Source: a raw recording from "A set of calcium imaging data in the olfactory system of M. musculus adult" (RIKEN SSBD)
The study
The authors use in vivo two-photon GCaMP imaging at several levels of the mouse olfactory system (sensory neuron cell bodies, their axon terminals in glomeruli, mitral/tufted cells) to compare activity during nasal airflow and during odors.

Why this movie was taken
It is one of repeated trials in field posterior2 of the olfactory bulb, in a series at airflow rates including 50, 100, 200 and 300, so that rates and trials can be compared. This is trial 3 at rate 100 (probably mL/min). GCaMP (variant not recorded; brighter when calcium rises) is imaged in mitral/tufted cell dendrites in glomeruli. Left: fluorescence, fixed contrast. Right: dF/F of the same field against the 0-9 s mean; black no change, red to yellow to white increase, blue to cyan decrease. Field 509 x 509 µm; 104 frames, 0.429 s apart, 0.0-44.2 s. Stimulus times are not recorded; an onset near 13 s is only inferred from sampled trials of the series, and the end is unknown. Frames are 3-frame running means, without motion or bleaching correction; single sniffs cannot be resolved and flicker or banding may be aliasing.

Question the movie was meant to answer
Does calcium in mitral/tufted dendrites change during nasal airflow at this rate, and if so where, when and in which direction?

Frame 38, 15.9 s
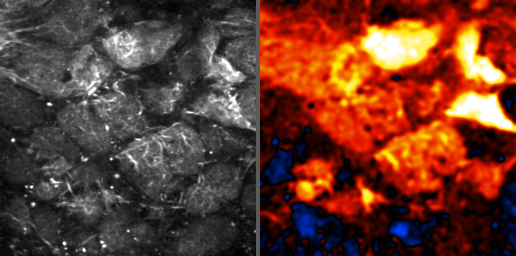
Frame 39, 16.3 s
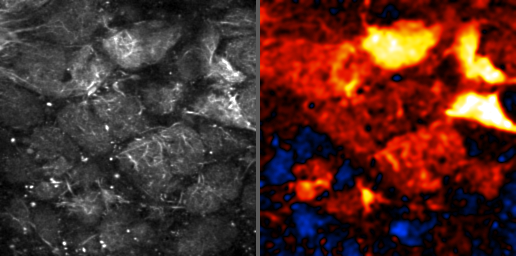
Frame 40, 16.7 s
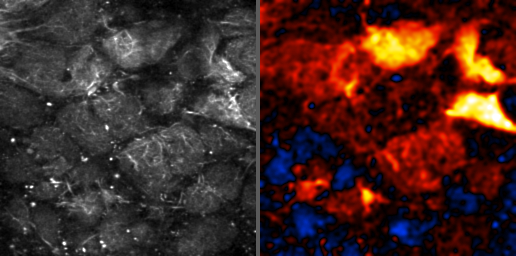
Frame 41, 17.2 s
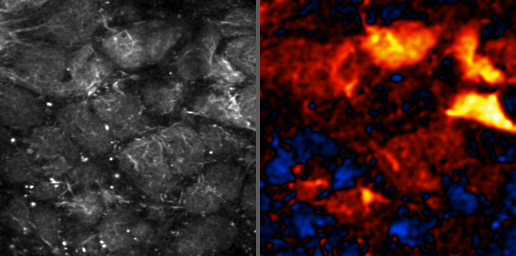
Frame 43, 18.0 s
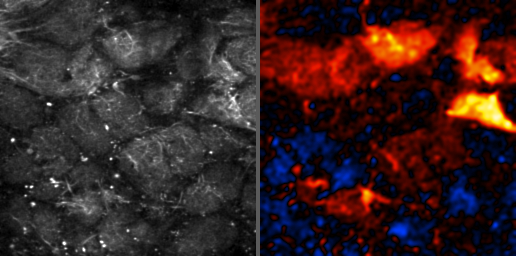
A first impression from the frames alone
One glomerulus signals mainly the inferred end of flow, after a slow climb out of suppression. Seen: this tuft is near its mean at 13.7 s, about 15% below it at 15.9 s, and climbs slowly from about 19 s. It then rises steeply at 23.6 s, in the same step as the wedge's fall, peaks near 24.9 s at about 87% and recovers by about 34 s. The notes record the same peak time in all four trials at this rate. Known: off-responses occur in some glomeruli and mitral cells. Inference: two processes may be at work, waning inhibition during flow (the climb) and a separate trigger at offset (the steep phase). Its neighbours are weak at offset, so the off-signal is specific to this channel and could encode the end of a mechanical or odor stimulus.

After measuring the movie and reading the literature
A glomerulus that brightens when airflow stops
In six of six recordings of one mouse smell-center field, one small glomerulus dims when air starts to flow and lights up when the flow apparently stops, and in the four weaker-flow recordings it also brightens slowly during the flow.

The decisive tests are missing: flow duration was not varied, valve and breathing traces do not exist, and the sensory input was not imaged. What follows concerns one glomerulus in one field; the end of flow is inferred.

When the field lights up at about 13 s, this small glomerulus stays near its mean, then falls to -17% at 15.9 s. It climbs from about 17 s, reaches +12% late in flow, rises steeply from 23.6 s and peaks at 24.9 s (+118% in linearised grey, about 73% decoded from the displayed map), falling below 10% by 33.5 s. Baseline noise is 2%. Motion is about half a pixel or less, the surrounding ring barely changes, no core pixel is clipped, and subtracting the ring keeps the result. The 3-frame running mean blurs the rise by about a frame each way and so limits timing, but cannot create it.

Early suppression and the late rise occur in 6 of 6 movies. The climb above baseline occurs in 4 of 6: the one at rate 50 and three at 100, not those at 200 or 300. The late level falls with rate, from +48% to -12%, while the steep step stays within 0.91-1.14; the displayed map agrees. So climb and step are separable, as the reader supposed, though single trials at three rates cannot show that the step is constant, and total peak height does fall with rate.

The proposed cause needs narrowing. Among other suppressed pixels, 0 of 346 at rates 50 and 100 recovered above +5% during flow, so suppression does not wane across the field. Growing excitation, or waning inhibition private to this glomerulus, remains untested. Plain rebound explains the fast phase poorly: no suppressed pixel elsewhere overshot early by 25% in five of six trials, and at rate 50 the step starts from a raised level. Yet slow overshoots in 11-39% of suppressed pixels show that some rebound may exist. At rate 50 visible neighbours are back near baseline before the burst, so their collapse is not its trigger. Specificity fails: at least four other regions rise at rate 100, more weakly. The burst is also later at high rate, unexplained. Returning breath, room odor or a fixed delay from onset are not excluded.

The nearest opened paper, PMC13066794, already describes rebound excitation after suppression in mouse mitral/tufted glomeruli for odors. PMC3578271 tied odor-off responses to offset with varied durations, and PMC3027679 showed airflow alone alters mitral/tufted firing. What may be new is the airflow case with a rate-dependent climb and a little-changed step. The likely source paper was not readable. Next: vary duration with logged valves and breathing, and image the axon terminals.

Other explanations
- Post-inhibitory rebound alone (20%). For: suppression precedes the transient in 6 of 6; a slow overshoot above 0.25 follows in 11-18% of suppressed grid pixels at 50 and 100, and 21% and 39% at 200 and 300, so some rebound exists in the field. Against: early overshoot above 0.25 in 0 of 194, 111, 90, 112 and 34 suppressed pixels in five trials, 12% of 33 at 300; correlation of suppression with early overshoot is inconsistent (-0.11 to 0.38); at rate 50 the tuft steps from +0.48. Calcium floor could hide unequal suppression.
- Return of natural breathing, room odor or changed sniffing (15%). For: several regions rise together and stay raised for seconds. No breathing trace; untestable.
- Delayed on-response at a fixed delay from onset (9%). For: only one duration exists, so nothing here rules it out directly. Against: wedge collapse and recovery of suppressed patches coincide.
- Odor contaminant, diluted at high flow (5%). For: climb largest at 50. Does not itself give the offset step.
- Motion, focus, spill or display artefact (under 1%): checks.

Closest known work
Nearest: PMC13066794 (opened in passages): mouse mitral/tufted glomeruli imaged with GCaMP6f; OFF responses anticorrelated with ON, rebound excitation of glomeruli after suppression during odor, release of inhibition proposed. Same: compartment, suppression then off-excitation. Left as new: airflow as the stimulus, and the climb during flow that depends on rate while the step changes little; neither seen in the passages read.
Others, opened in passages:
- PMC3578271: odor OFF responses in juxtaglomerular cells (3%) and glomerular regions (2%), tied to offset by varied durations, the control missing here.
- PMC3027679: deodorized airflow changes mitral/tufted firing in rat (12 of 45 cells), several rates; no off-response in passages read.
- PMC6397952: mitral/tufted cells selective for odor increments or decrements.
- PMC11908152: suppression grows with excitation as odor concentration rises.
- PMC8059884: suppressed mitral/tufted calcium nearly always accompanies reduced glutamate, so suppression may come from input.
- PMC13116878: cites airflow responses in about 50% of sensory glomeruli and 80% of mitral glomeruli from Iwata 2017.

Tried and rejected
- Motion, focus, saturation, black clipping, neuropil spill: rejected.
- Uniqueness of the off-signal: rejected.
- Field-wide waning of suppression as cause of the climb: 0 of 346 suppressed pixels.
- Rebound scaled by suppression: not seen for the fast phase; slow overshoots exist.
- Deconvolution at 1.5 and 3.0 s decay: offset drive is a transient of about 1.5-2 s; decay constants assumed, running mean broadens it.
- Script failures; one search refused by limit.

